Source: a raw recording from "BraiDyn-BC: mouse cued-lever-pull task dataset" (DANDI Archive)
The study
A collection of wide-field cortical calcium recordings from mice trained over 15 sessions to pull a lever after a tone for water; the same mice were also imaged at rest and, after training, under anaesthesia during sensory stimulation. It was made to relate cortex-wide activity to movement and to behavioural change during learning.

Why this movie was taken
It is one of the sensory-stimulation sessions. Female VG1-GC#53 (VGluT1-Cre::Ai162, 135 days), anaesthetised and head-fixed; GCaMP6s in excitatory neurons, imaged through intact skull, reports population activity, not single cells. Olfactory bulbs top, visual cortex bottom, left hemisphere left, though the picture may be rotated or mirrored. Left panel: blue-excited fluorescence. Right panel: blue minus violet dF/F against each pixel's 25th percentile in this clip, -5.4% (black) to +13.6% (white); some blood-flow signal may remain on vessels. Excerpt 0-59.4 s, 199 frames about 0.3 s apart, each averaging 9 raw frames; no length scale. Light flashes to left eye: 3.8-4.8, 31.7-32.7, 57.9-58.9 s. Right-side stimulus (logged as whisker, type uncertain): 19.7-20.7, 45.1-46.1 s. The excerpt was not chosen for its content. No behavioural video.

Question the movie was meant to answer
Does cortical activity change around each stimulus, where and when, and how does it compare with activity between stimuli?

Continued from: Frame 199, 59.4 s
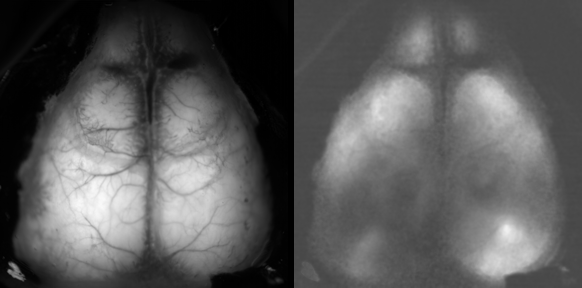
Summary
Recurrent excitation, adaptation and long-range connections probably generate this anaesthetised cortex's slow rhythm. Excitatory populations in both hemispheres fire together, fall quiet and re-ignite about every 2 s (1.2-3.9 s between peaks), without needing a stimulus. Callosal fibres probably help pair the hemispheres: mice lacking the corpus callosum have less synchronised slow waves (PMC5174115).

Waves have no fixed route. Posterior and midline cortex led early (0-0.6 s) and at 27.0 s, frontal and anterolateral cortex led at 6.9, 9.0, 37.8, 48.0 and 52.5 s, and medial parietal foci led at about 16.5 s on the left, 28.8-29.4 s mainly on the right and 54.9 s on both sides. Endings also reverse: posterior cortex persists at 26.1 s, frontal cortex at 36.0 and 54.3 s.

Flashes fell on different phases of this rhythm. Right visual cortex rose within about 0.4 s of the first flash as the left fell, and dominated to 7.2 s; it led at 32.1-32.4, 33.9 and 58.5-59.4 s, but left was stronger at 33.0 s. The second right-side stimulus coincided with the movie's largest left bias in lateral somatosensory cortex (45.6-45.9 s). The olfactory bulbs brightened on a slower schedule, strongest at about 24-25.5 s.

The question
The movie answers this partly. Activity changes around every stimulus, but equally large changes occur between them; what differs is side. Flashes probably bias visual cortex toward the right, as a crossed left-eye pathway predicts. The first flash is the best case: opposite changes in the two hemispheres by 4.2-4.5 s and a right lead of over 6% dF/F at 6.3 s, the largest of the movie. Two other anaesthetised mice from this dataset shifted activity the same way within about 0.5 s of flashes. Against it, visual cortex was already active before the third flash, left led at 33.0 s, and a right lead of nearly 4% arose without light at 19.2 s. For the right-side stimuli, the left parietal focus at 20.1 s began before onset, at 19.2 s, and is not a response. The left lateral rise at 45.6 s is a candidate barrel response, where whisker stimuli also acted in the other two mice, but it began before onset and left visual cortex rose with it. Three flashes and two right-side stimuli are too few; phase-matched averaging over many trials is needed.

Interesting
1. Presumed primary visual cortex can be nearly excluded from a wave (3.0-3.3, 55.2 s) or outlast it as compact foci (10.8, 13.5-14.1, 39.6 s). Its excitability may drift separately, through inhibition or thalamic drive. I am confident of the pattern, not the cause. Map the areas by retinotopy, then record visual thalamus and cortical interneurons during waves.

2. Paired medial parietal foci ignite almost together in an otherwise silent cortex (54.9 s), yet are weaker than their surroundings in other waves (40.5-46.2 s). They may be excitable hubs linked by callosal or shared thalamic input. Seeding is moderately likely; hub status is a guess. Silence one focus optogenetically and measure wave starts and the partner's activity.

3. The olfactory bulbs rise from about 18.6 s, stay active across cortical lulls, decline to baseline by about 36 s and return by 59.4 s, usually left more strongly. Breathing, odour, arousal or basal forebrain input could drive them; stimulating that input changed bulb firing for 2-35 s in anaesthetised mice (PMC3778317). I am confident this slow change is not the cortical rhythm, although a small ripple in the bulbs follows the cortex, by scattered light or real coupling. I am less sure it is wholly neuronal. Record respiration, block each nostril in turn and check the violet channel.

